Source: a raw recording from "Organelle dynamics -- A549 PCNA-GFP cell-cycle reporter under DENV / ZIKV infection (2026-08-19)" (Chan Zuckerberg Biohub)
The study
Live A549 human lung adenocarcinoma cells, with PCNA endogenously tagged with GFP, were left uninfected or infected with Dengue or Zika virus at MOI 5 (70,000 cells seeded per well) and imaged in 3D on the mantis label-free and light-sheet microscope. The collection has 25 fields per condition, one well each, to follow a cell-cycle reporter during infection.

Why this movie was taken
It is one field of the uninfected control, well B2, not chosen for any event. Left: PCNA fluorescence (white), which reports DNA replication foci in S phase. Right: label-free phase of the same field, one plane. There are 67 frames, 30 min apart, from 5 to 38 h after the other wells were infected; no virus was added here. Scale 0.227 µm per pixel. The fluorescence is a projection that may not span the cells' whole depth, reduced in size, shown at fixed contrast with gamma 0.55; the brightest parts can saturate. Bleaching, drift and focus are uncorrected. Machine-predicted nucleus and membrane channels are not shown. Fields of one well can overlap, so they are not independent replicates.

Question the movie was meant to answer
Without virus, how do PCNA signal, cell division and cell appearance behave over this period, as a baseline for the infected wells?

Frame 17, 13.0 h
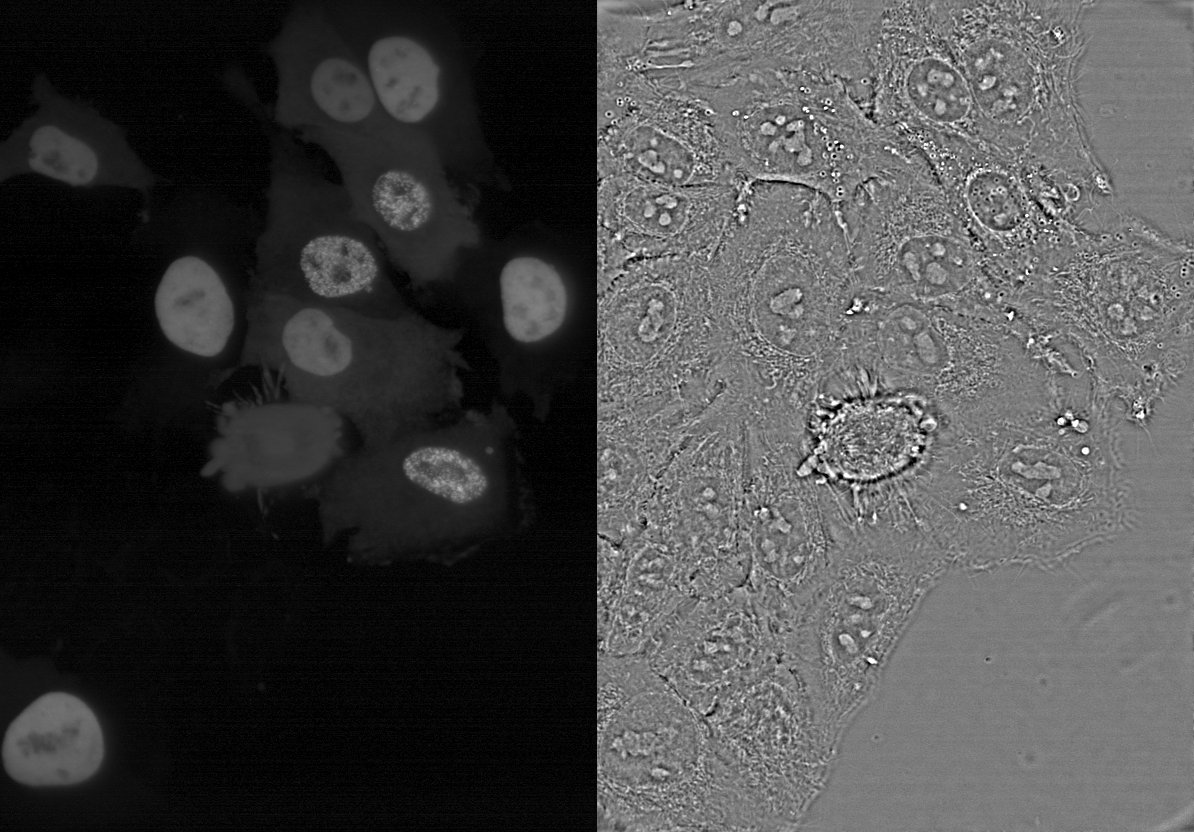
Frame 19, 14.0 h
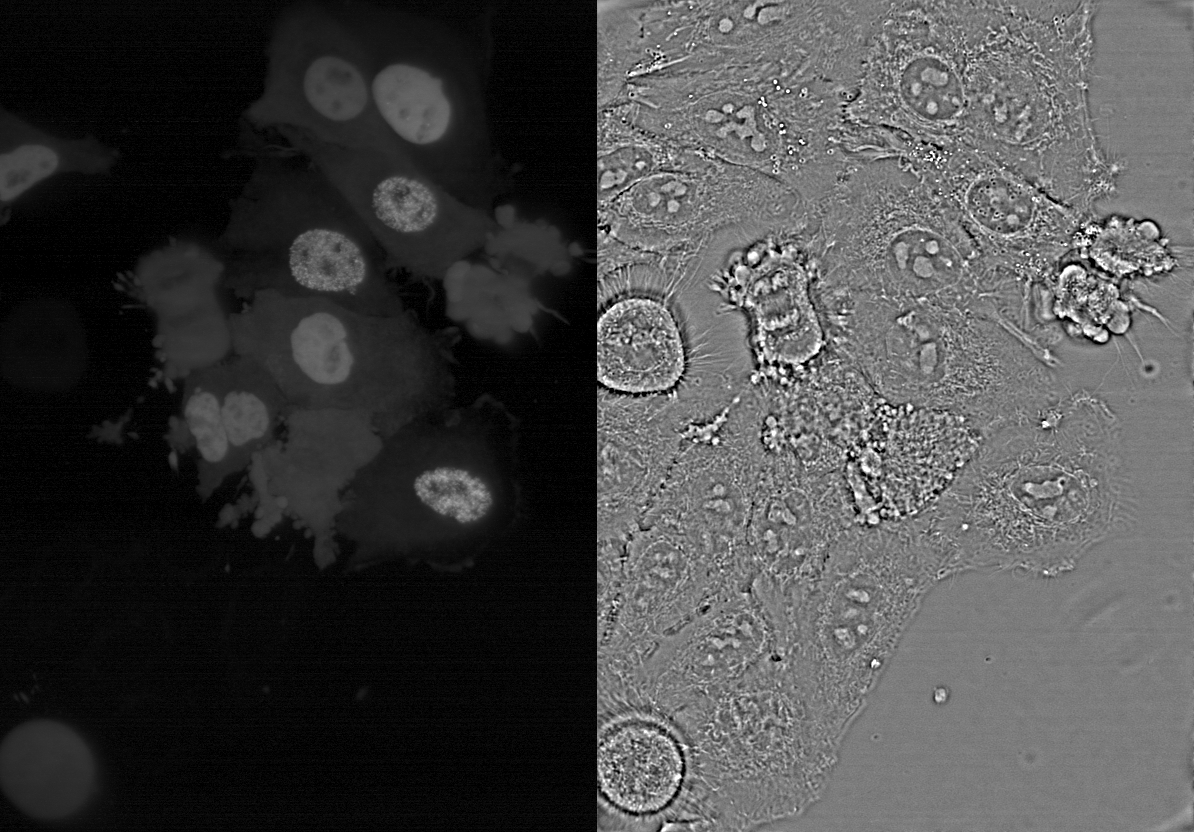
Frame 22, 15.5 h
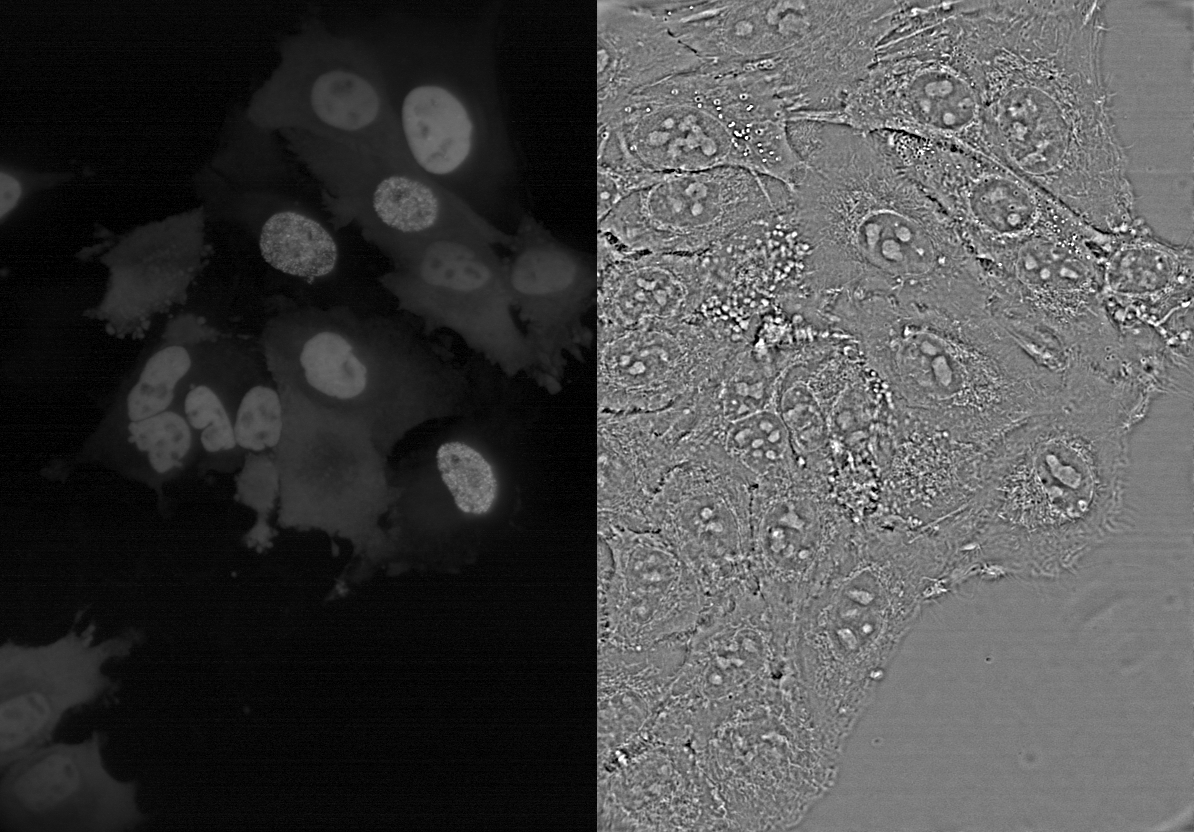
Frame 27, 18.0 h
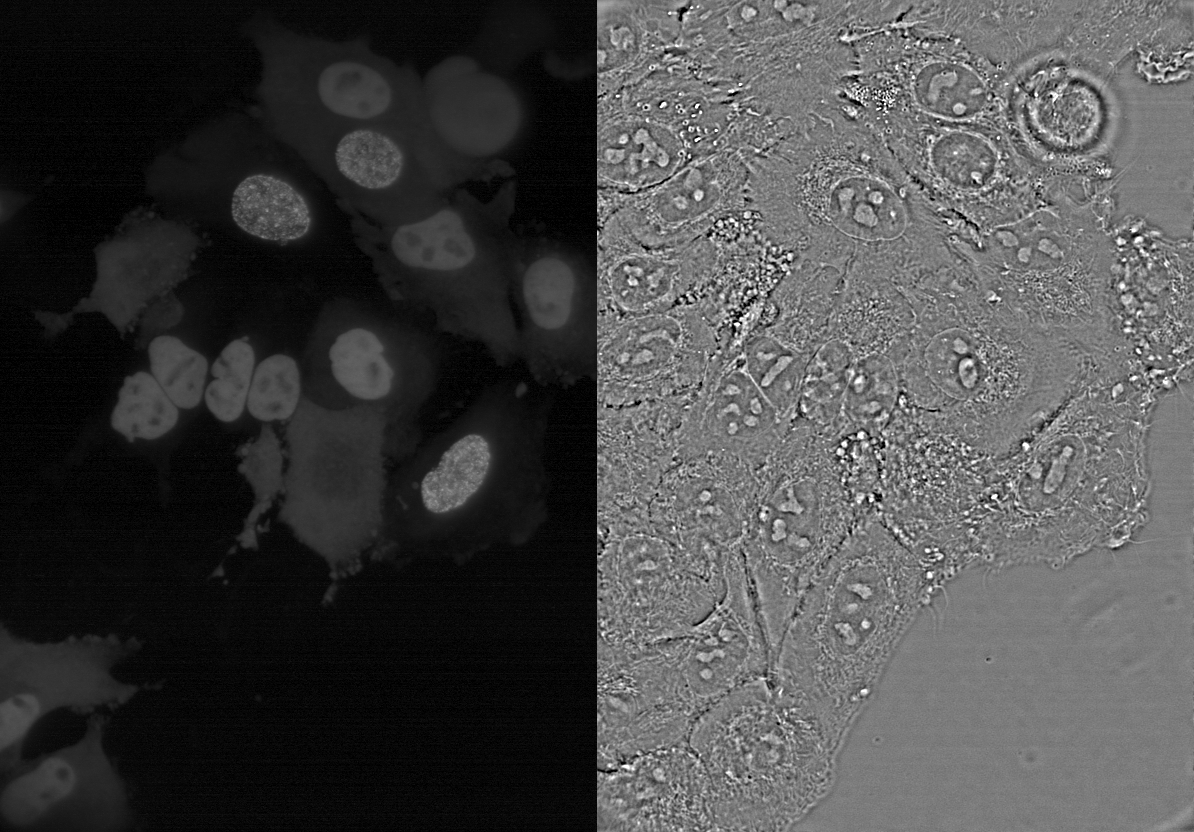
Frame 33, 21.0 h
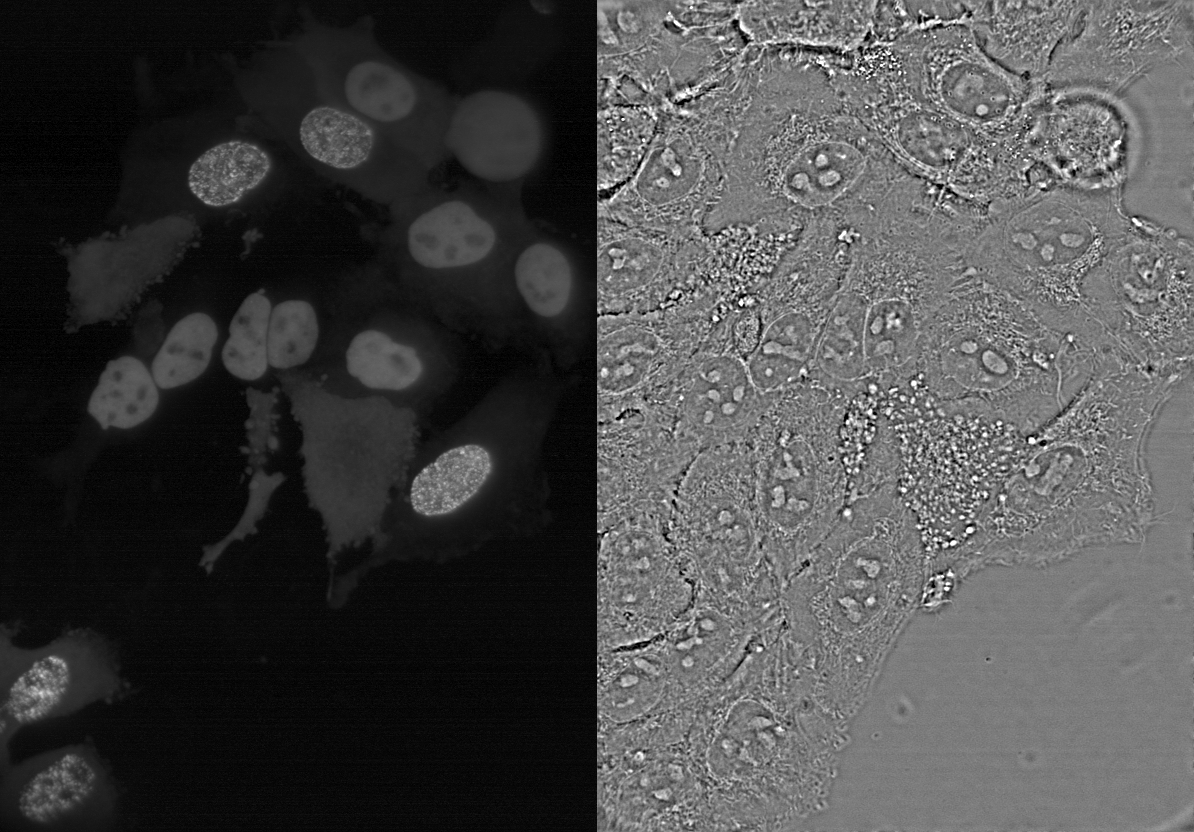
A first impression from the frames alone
Abnormal mitoses cluster in one cohort that was in S phase when imaging began. Seen: of five cells in S at 5 h, two appear to fail nuclear partition and one stays rounded without cleaving for about 16 h. A fourth, the laggard, yields a daughter with a multilobed nucleus. Reporter cells dividing near 6 and 8 h look normal, as does the upper-left cell at 29 h. Inference: something acting on S-phase cells around the start of imaging, such as light dose, seeding or medium change, may have caused damage carried into mitosis. Chance in one small lineage cluster, or a shared inherited defect, is also possible.

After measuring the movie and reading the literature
Two neighbouring cells each pinched off a nucleus-free daughter
In one uninfected lung-cancer culture, two touching cells divided about an hour apart so that one daughter appeared to keep both nuclei and the other none, while a third cell stayed rounded for most of a day; but similar-stage cells in four other fields mostly divided normally, so an injury to cells copying their DNA when filming began is not supported.

Not run, and needed for any cause: unimaged or fixed controls, a score of all 25 fields, and reporter-negative cells. Those tests decide whether light or handling is to blame; they could not be done here.

What is seen. Six nuclei carry replication foci at 5 h. One, in late S, divides normally and was omitted by the first reader. Of the other five, one divides normally, one yields two daughters of which one later has a bilobed nucleus, and one rounds at 16.5 h without cleaving by 38 h. The last two, 2 of 6, do not simply fail to divide. Each cleaves, about 1 h apart, but both nuclei appear in one piece and none in the other. The nucleus-free pieces keep diffuse PCNA until they shrink at about 27 and 29 h. One nuclear pair enters S in step; the other is only roughly in step.

What is inferred. A displaced furrow or spindle would explain the two unilateral divisions, but nothing marks spindle, cortex or DNA, and frames are 30 min apart. The fluorescence is a projection that may miss depth, and phase is one plane, so a nucleus hidden in a piece, or overlap of cells, is unlikely but not ruled out; the lower piece has a shallow dim centre.

Was S phase at the start the cause? In four other fields of the well, about 14 S-at-start cells were followed. None divided unilaterally or arrested, one gave a multilobed daughter and two had clefted nuclei. This cuts both ways. The main field is an outlier (severe 3/6 v 0/14, P=0.018; lenient 4/6 v 3/14, P=0.12), a post hoc comparison of related cells. Yet a stage-specific insult shared by the well should have appeared in its other fields. Abnormal daughters also arise late from cells outside S at the start (B_2_0136, B_2_0072, B_2_0043), and a multinucleate cell present at frame 1 divides in three. These late cases are mostly lobed rather than unilateral.

Best reading: background mitotic error, bunched by chance or kinship; the five cells left S within about an hour, which suits kinship without proving it. A contact effect between the two touching cells rests on n=2. Light can harm mitosis (PMC10620154), and a general contribution is not excluded.

The record reports none of this. Binucleation through an unstable division plane is known (PMC5438690); two unilateral cleavages in neighbours are a new case of that kind. Practically, uninfected wells contain such cells, so they should not by themselves be read as viral damage.

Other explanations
1. Insult to S-phase cells at the start of imaging: about 12%. For: cluster and timing, P=0.018 for severe outcomes. Against: 2 of 6 in this field normal; 0 of about 14 severe elsewhere, presumably with the same handling and light; errors in cells outside the cohort. Decisive test (unlit wells, all 25 fields) could not be run.
2. Local contact effect between the two touching dividing cells (f17-20): about 15%. For: contact, 1 h spacing, same outcome, strong blebbing. Against: n=2 cells in one field, 0 of 4 other fields, no cortex marker, 30 min sampling.
3. Cumulative light damage through filming: about 6%. For: abnormal daughters after 25 h; light is known to harm mitosis. Against: abnormal nuclei already at frame 1; late normal divisions (for example main f48, B_2_0098 f63).
4. Artefact of projection or overlap, or a nucleus that fails to import PCNA in the 'anucleate' piece: about 5%. For: projection may not span the depth; shallow dim centre in the lower piece; no DNA channel. Against: two nuclei for each mother are accounted for next door; no nuclear signal for over 10 h in either piece.
Shared inherited defect is inside the best explanation and cannot be separated from chance here.

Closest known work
PMC5438690 (opened at passages), the nearest: in tumour spheroids chromosomes separate, the division plane is unstable, daughters move and cytokinesis fails, giving binucleate G1 cells. Same: both chromosome sets end in one cell. Differs: spheroids of TSA/pc, HEK293 and HeLa; cleavage fails, with no anucleate daughter in the passages read. Left as new: only that 2 neighbouring A549 cells in a monolayer cleaved with both nuclei on one side.
PMC10620154 (opened at passages): strong 488 nm light prolongs mitosis in RPE1. Same: a possible cause, and late division. Differs: delay, 3 min sampling, no displaced cleavage in the passages read.
PMC4773363 (abstract only): one-to-four division and a dinucleate daughter in SW1736 cells. Multipolar, so nearer to the B_2_0098 tripolar case.
PMC12695650 (abstract only): spontaneous mitotic errors by live imaging; general background.
PMC12738901 (abstract only): mitotic timing as a readout of phototoxicity.
Searches 32, 36 and 39 returned no anucleate-plus-binucleate division in human cells; the searches were few.

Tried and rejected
Whole-cell segmentation to test conservation of PCNA: neighbours merged, totals unusable. Fixed point samples of the lower piece missed the body at f19, f20 and f33. Nuclear synchrony as proof of one shared cytoplasm: weakened, because the left pair is only roughly in step, and nuclei of the multinucleate cell in B_2_0098 leave S at different times (f52 v f56-57). Zoomed views of the f19 anaphase and of phase in the anucleate pieces could not be shown (picture limit). Reporter-negative divisions are visible in phase but nuclear outcome was not scored, so positive v negative cells were not compared. The main-field division at f49-50 ended with two close nuclei, in one or two cells; unscored. Dengue not scored; Zika and unimaged wells not examined.

